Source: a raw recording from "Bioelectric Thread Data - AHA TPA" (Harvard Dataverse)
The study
Bioelectric threads are fibrin threads seeded with human iPSC-derived cardiomyocytes (WTC-GCaMP6f line), meant to carry excitation between pieces of heart tissue. This dataset was collected to test delivering them by suturing into an isolated, Langendorff-perfused healthy rat heart.

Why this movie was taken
It is one of repeated trials on one heart that received three sutures in turn; here suture 2 is in the left ventricle. Trials are not independent samples. Left: raw fluorescence, grey (inferred green camera, gamma 0.7). Right: dF/F, 0-21.5%, square-root scale, black-purple-orange-pale yellow, against a 4 s running baseline, lightly smoothed and damped in dim areas. The channel mixes GCaMP6f calcium (human cells only) with weak di-4-ANEPPS voltage signal from the rat heart (1-2%, brightening on depolarisation). The trigger logged 8 pulses, first at 0.54 s, then every 2.000 s; a stimulus does not imply a response. Electrode site not recorded (probably the suture). 546 frames of 30 ms, each averaged from 1 ms frames, cover the whole recording, 0-16.38 s. About 33 µm per pixel before 3x enlargement. Motion is uncorrected, so flicker at edges or texture can be movement and glow beside tissue scattered light. Use of a contraction blocker is not recorded.

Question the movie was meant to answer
Does fluorescence in the suture or heart change during 0.5 Hz pacing, where, and with what timing relative to the stimuli?

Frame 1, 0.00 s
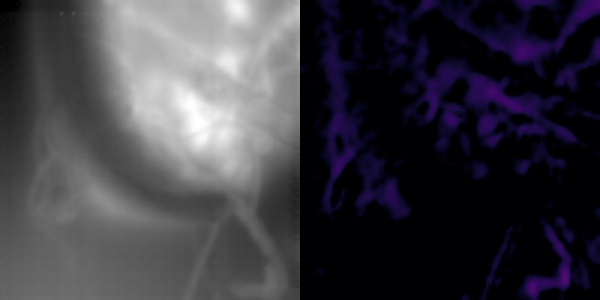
A rat left ventricle, kept alive by Langendorff perfusion, carries a stitched fibrin thread seeded with human iPSC-derived cardiomyocytes. The bright tissue is the ventricular wall, and the strands leaving its lower margin, one ending in a bend, are probably free lengths of suture. In cardiomyocytes, depolarisation opens L-type calcium channels, calcium entry releases more from the sarcoplasmic reticulum, and contraction follows. The human cells report that calcium rise through GCaMP6f, whereas the rat myocardium reports only a 1-2% di-4-ANEPPS voltage change. Pacing at 0.5 Hz will test whether the thread's cells fire with each pulse. A perfused rat heart usually beats much faster than this if its own pacemaker is intact, so the ventricle need not follow the stimuli.

No pulse has been delivered yet; the first comes at 0.54 s. The thread's cells show no strong calcium transient: dF/F is weak and patchy along the strands, over the ventricle and even in the glow beside it. Because the patches follow edges and texture and extend beyond the tissue, much of this is probably movement of a beating or swaying heart. Residual calcium or a spontaneous beat in the strands cannot be excluded from one frame.

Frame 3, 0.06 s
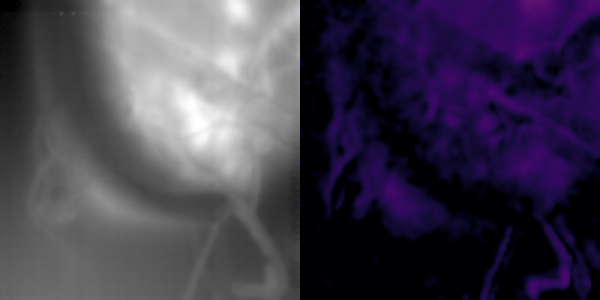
The rat ventricle has probably begun a beat of its own: dF/F rises almost together across the wall within 60 ms, filling areas that were blank, and the first pulse is still about 0.5 s away, so pacing cannot be the cause. Rat ventricle typically conducts at roughly half a metre per second or more, so a wavefront could cross these few millimetres within one 30 ms frame; a near-simultaneous rise with no clear direction is what di-4-ANEPPS would then show. The gain is small and greatest in the wall farthest from the free strands and near where they leave it. Contraction could add to it, although the raw outline barely shifts.

The free strands keep much the same weak signal, so their human cells show no clear calcium transient accompanying this rise. The glow beside the heart brightens too, as scattered light from the wall would. The broad rise makes movement alone a less complete explanation than I first suggested.

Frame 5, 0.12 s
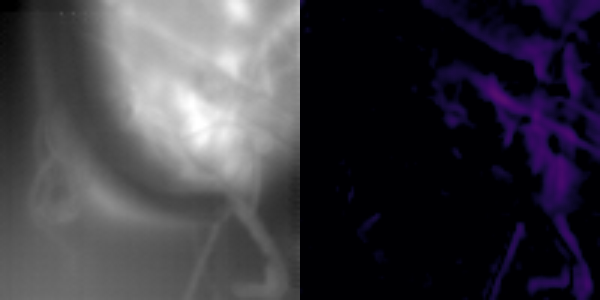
The rat ventricle is probably repolarising. The broad dF/F gain largely drains from the wall by 0.09 s and shrinks further by 0.12 s, still well before the first pulse. Rat ventricular action potentials are short, typically tens of milliseconds, because a strong transient outward potassium current cuts them off early, so a di-4-ANEPPS signal this brief would fit. The glow beside the heart fades too, as its scattered light should, but a passing contraction or change in illumination could do the same.

What remains lies along a line crossing the wall, its side branches, the tissue where the free strands leave, and the strands themselves. Human iPSC-cardiomyocytes usually clear calcium over hundreds of milliseconds, so GCaMP6f in the thread could outlast the rat signal. However, these strands were already faintly lit at 0 s and show no clear new rise, and the thin, edge-following pattern equally suits small movements of the contracting heart. A thread response is not established.

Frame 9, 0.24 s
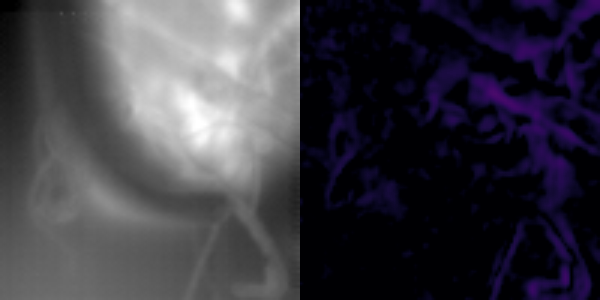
The rat ventricle is probably contracting and then starting to relax after its beat at 0.06 s, without firing again. From 0.12 to 0.21 s the residual pattern on the wall and strands hardly changes, and the wall reaches its furthest mechanical shift around 0.15-0.18 s after depolarisation, the order expected when calcium release and shortening follow the action potential. At 0.24 s faint dF/F reappears in patches over the wall and in the glow beside it, but the smooth part of the wall does not brighten broadly as it did at 0.06 s, so this is not a second beat. The first pulse is still 0.3 s away.

The new patches include thin arcs along wall texture, and signal in the strands breaks into edge-like lines while weakening near their exit, as movement would produce. The thread's human cells show no new calcium rise. The strands' nearly steady signal until 0.21 s also weakens the idea of a decaying GCaMP6f transient; a small positional offset from the running baseline is likelier.

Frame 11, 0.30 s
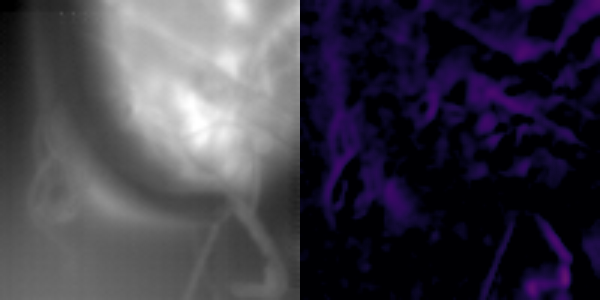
The rat ventricle is shifting mechanically, probably relaxing back from its contraction, rather than firing an action potential. A depolarising wall should brighten broadly within a frame or two, as it did at 0.06 s. Here dF/F strengthens in some wall patches, stays patchy in others, and is lost where the free strands leave. The largest gain builds over 60 ms outside the main wall, in the glow and the looped structure beside it, so scattered voltage signal alone is a poor explanation.

The strands' signal changes from paired edge lines to single, slightly displaced bands, as a tugged thread would produce. The bent strand is somewhat brighter, but without a separable rise its human cells show no convincing GCaMP6f transient. The first pulse is still 0.24 s away, so none of this is a paced response.

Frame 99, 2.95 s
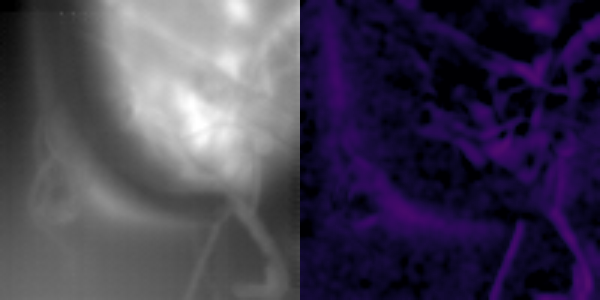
The rat ventricle keeps its own beat straight through the first two pulses, at 0.54 and 2.54 s, while the human cells in the thread stay quiet. The wall gives eight brief, broad di-4-ANEPPS rises between 0.39 and 2.73 s, one about every 0.34 s, with no extra beat, pause or reset. Each pulse fell about 0.14 s after a beat, when the wall's voltage signal was already back at baseline, and the next beat came on schedule 0.18-0.19 s later. The rise just before 2.77 s is therefore the next intrinsic depolarisation, not a late response to the second pulse.

That rise drains by 2.83 s. Central streaks present before it give way to a meshwork along the wall texture by 2.89-2.95 s, as expected if contraction shifts the wall after it depolarises; scattered light probably adds to the glow.

Neither the bent nor the straight strand shows a GCaMP6f rise after either pulse. Their signal alternates between single and paired lines once per beat and swaps flanks, which is displacement rather than calcium.

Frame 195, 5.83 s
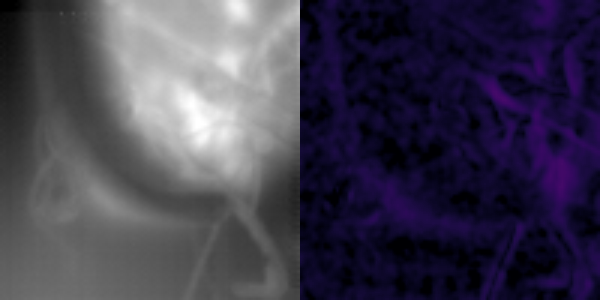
The rat ventricle keeps beating at its own rate, about 178 per minute, and ignores the pulse at 4.54 s: that pulse fell about 0.12 s after one beat, and the next came on time at 4.77 s. A clear example of the cycle ends the interval. A texture pattern near the strands' exit, held until 5.59 s, gives way by 5.71 s to central streaks; the wall brightens broadly at 5.77 s while those streaks stay in place, fades at 5.80 s, and returns to the first pattern by 5.83 s. That order suits di-4-ANEPPS reporting depolarisation just before contraction.

The heart also makes a slower movement. Between about 4.1 and 4.6 s the wall shifts by roughly 15-20 µm, the glow beside it loses about 4% of its brightness, and both then drift back while the beat continues. The steady bath signal argues against a change in illumination, and the shift starts before the pulse, so it is not a paced response; perfusion flow or pressure could move the heart this way, but nothing here reports it.

In the free strands, dF/F alternates between single and paired lines within one beat and shows no sustained rise after the pulse, so the human cells did not fire.

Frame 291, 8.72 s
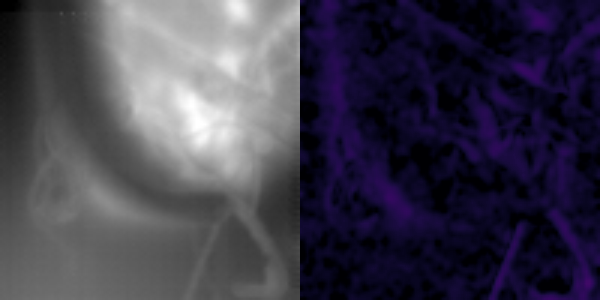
The rat ventricle still follows its own pacemaker, and the pulses at 6.54 and 8.54 s add no beat. The pulses creep earlier in the cardiac cycle, because six beats last slightly longer than one 2 s pacing interval: the first of these fell about 0.10 s after a beat and the second about 0.08 s after. The wall brightens broadly at 8.48 s, as di-4-ANEPPS would on depolarisation, fades by 8.54 s, and gives no second broad rise by 8.72 s. From 0.06 to 8.48 s the beats keep one 0.34 s rhythm, so no pulse has reset it.

In isolated rat hearts the ventricle can be re-excited only about 35 ms after a beat (PMC4848716), so it had probably recovered at least partly by both pulses. The stimulus probably did not reach it with enough strength, perhaps because the electrode sat on the suture, although refractoriness at 0.08 s is not excluded in this heart.

Central streaks precede the rise and begin returning by 8.72 s; they probably mark the wall's position late in relaxation. Both free strands strengthen into single bands between 8.60 and 8.72 s, but similar bands appeared at about the same beat phase at 0.30 s, before any pulse, and nothing rises beyond the usual cycle, so this is displacement rather than a GCaMP6f transient.

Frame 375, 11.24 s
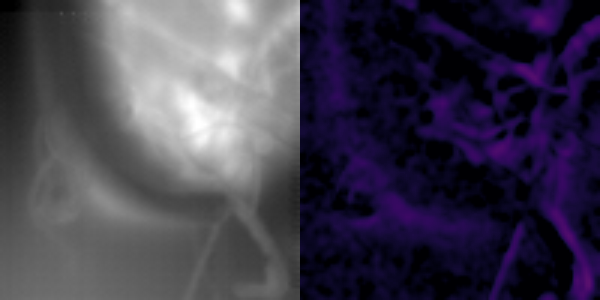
A small cluster of human cardiomyocytes in the sutured wall has probably fired, the first good candidate for a thread signal in this recording. A compact GCaMP6f-like spot near the wall's free edge begins to brighten at about 10.5 s, peaks near 10.8 s at roughly 3% dF/F, falls to half about 0.3 s later and is nearly gone by 11.24 s. It holds its place through two ventricular beats while the surrounding texture cycles, and the raw fluorescence there rises by about 3.5% against the neighbouring wall, so repeating motion does not explain it. The smooth rise and slower fall suit a calcium transient in cells buried in the wall, although a passing highlight cannot be fully excluded.

The rise is already under way in the frame just before the pulse due at 10.54 s, so the pulse is probably not its cause unless the frame and trigger times are off by a frame or two. Nothing similar appears there after the earlier pulses. Spontaneous firing, common in iPSC-cardiomyocytes, is likelier.

The rat ventricle beats at about 10.47 s, just before the spot appears, but one coincidence does not show coupling, since the beats on either side leave no such signal. It depolarises again at about 11.15 s, eight 0.34 s beats after 8.48 s, so its rhythm is unreset. The free strands show only the familiar shifting bands.

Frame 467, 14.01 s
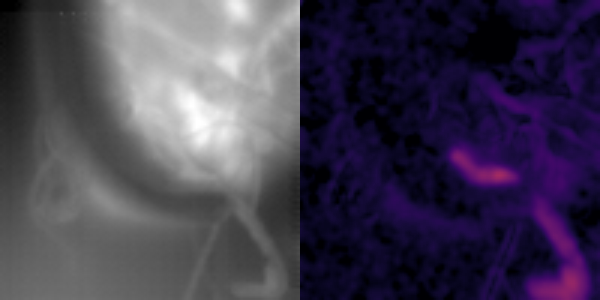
Human cardiomyocytes in the thread fire in a large calcium transient, by far the clearest thread signal so far. GCaMP6f starts to rise at about 13.3 s where the bent strand leaves the wall, spreads out along that strand to its tip within about 0.08 s, and also lights the kinked segment on the wall's lower edge, whose far end rises about 0.12 s after the start. That graded order suggests excitation passing through connected cells in both directions at roughly 1-2 cm/s, slow even beside the 10-20 cm/s usual for stem-cell-derived heart tissue (PMC12547514), although 30 ms frames and indicator kinetics limit the estimate. The bent strand peaks near 13.6 s, reaching the top of the 21.5% dF/F scale, and the kinked segment about 0.1 s later. Both then fade in place, to half in about 0.2 and 0.24 s, and the raw fluorescence rises and falls with them, so movement cannot explain it. Falling calcium probably reflects SERCA refilling the sarcoplasmic reticulum, helped by Na/Ca exchange.

The rise begins about 0.75 s after the pulse due at 12.54 s, too late for direct capture, and the spot at 10.5 s, a separate site, rose about when its pulse fell. Spontaneous firing is the better reading.

The rat ventricle keeps its 0.34 s rhythm throughout, including beats at about 13.53 and 13.86 s. Its beats do not restart the thread's calcium, and the thread's firing adds no ventricular beat. The straight strand shows only motion lines; it is probably without active cells.

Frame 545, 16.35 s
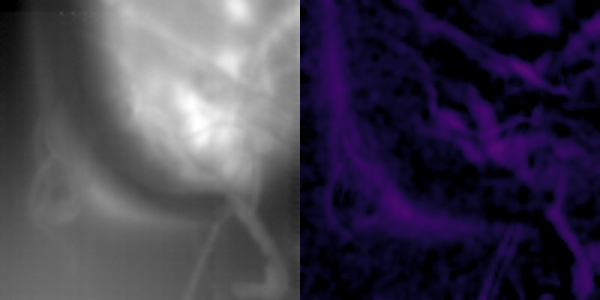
Human cardiomyocytes in the thread finish clearing calcium and do not fire again, while the rat ventricle keeps its own beat. The bent strand and kinked segment fade through about 14.5 s, leaving a small remnant at the kinked segment's end that is gone by about 15 s. The last logged pulse, at 14.54 s, is followed by no new GCaMP6f rise in the remaining 1.8 s, which argues further that firing is spontaneous or intermittent rather than locked to pacing, although cells still recovering from the last transient may have been less excitable.

A rounded dim patch drifts across the wall to the strands' exit until about 15.1 s, then appears bright against the dark bath from about 15.2 s and slides along the bent strand until about 15.7 s. This is probably loose material or a droplet in the perfusate; because it travels, the bright spot should not be read as thread calcium.

The ventricle depolarises broadly at 16.23 s, seven beats of 0.34 s after 13.86 s, and is dim again by 16.29 s. The pulse at 14.54 s nearly coincided with a beat, so it probably met refractory muscle, and the next beat came on time. The central streaks are in place before the 16.23 s rise and give way to the meshwork by 16.35 s, fitting contraction that follows excitation. No beat in this interval is followed by a thread rise, so coupling is not demonstrated.

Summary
A perfused rat left ventricle beats on its own pacemaker while a stitched fibrin thread of human iPSC-cardiomyocytes fires rarely and apparently independently. The ventricle depolarises 49 times, every 0.34 s (178 per minute), each time giving a brief, broad di-4-ANEPPS rise that drains within about 60 ms. The wall's texture and the strands then shift, most at 0.15-0.18 s after the rise, as expected if calcium release and contraction follow excitation.

The thread's human cells were quiet for most of the recording. A compact spot in the wall, probably calcium in buried cells, rose from about 10.5 s, peaked near 10.8 s and faded by about 11.3 s. The main transient began at about 13.3 s where the bent strand leaves the wall, spread to its tip and to the kinked segment within about 0.12 s, peaked near 13.6-13.7 s and was largely cleared by about 14.5 s, with raw fluorescence rising and falling too. The straight strand never showed a convincing transient. A bright spot sliding along the bent strand at 15.2-15.7 s is a drifting object, not calcium.

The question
Fluorescence changes in both tissues during 0.5 Hz pacing, but neither follows it. All eight pulses leave the ventricular rhythm without an extra beat, pause or reset, and that rhythm precedes the first pulse. In the thread, eight pulses accompany one large transient, starting about 0.75 s after the 12.54 s pulse, and one small spot whose rise was already under way just before the 10.54 s pulse. No thread rise followed the others. The same suture fired twice, about 3.6 s apart, in an unpaced trial; in three other paced trials it fired not at all, or from about 0.2 to 1.3 s after a pulse. Spontaneous firing is therefore the best reading. Occasional slow or delayed capture is not excluded, because events are few, the electrode site is unrecorded and motion is uncorrected.

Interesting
First, six beats last slightly longer than one pacing interval, so successive pulses fell from about 0.15 s to about 0.03 s after a beat. Isolated rat ventricle can have an effective refractory period near 35 ms (PMC4848716), although another laboratory reports action potentials of about 94 ms (PMC4997968). The early pulses should have met excitable muscle, and only the last clearly risked refractoriness, so the stimulus probably did not reach the ventricle with enough strength. I am sure of the timing, less of the reason; varying current and electrode site, with pulses timed well after a beat, would test it.

Second, the ordered spread at 13.3-13.5 s suggests conduction through one connected thread from a start near the wall, at roughly 1-2 cm/s, rather than separate firing of its parts. The kinked segment peaked about 0.1 s later and fell slightly more slowly, which may reflect local calcium handling. In the unpaced trial the kinked segment led, so the starting site may vary. Confidence is moderate; faster, motion-corrected imaging with voltage would settle it.

Third, the wall shifts and the glow drops by about 4% at 4.1-4.6 and 12.2-12.7 s, about 8 s apart, then both drift back. The shift starts before the nearest pulse, the bath signal stays steady, and similar drops occur in the other paced trials, with comparable ones in unpaced trials. Slow movement of the heart is therefore likelier than illumination or pacing. Its cause, perhaps perfusion flow or pressure, is a guess that a pressure record would test.

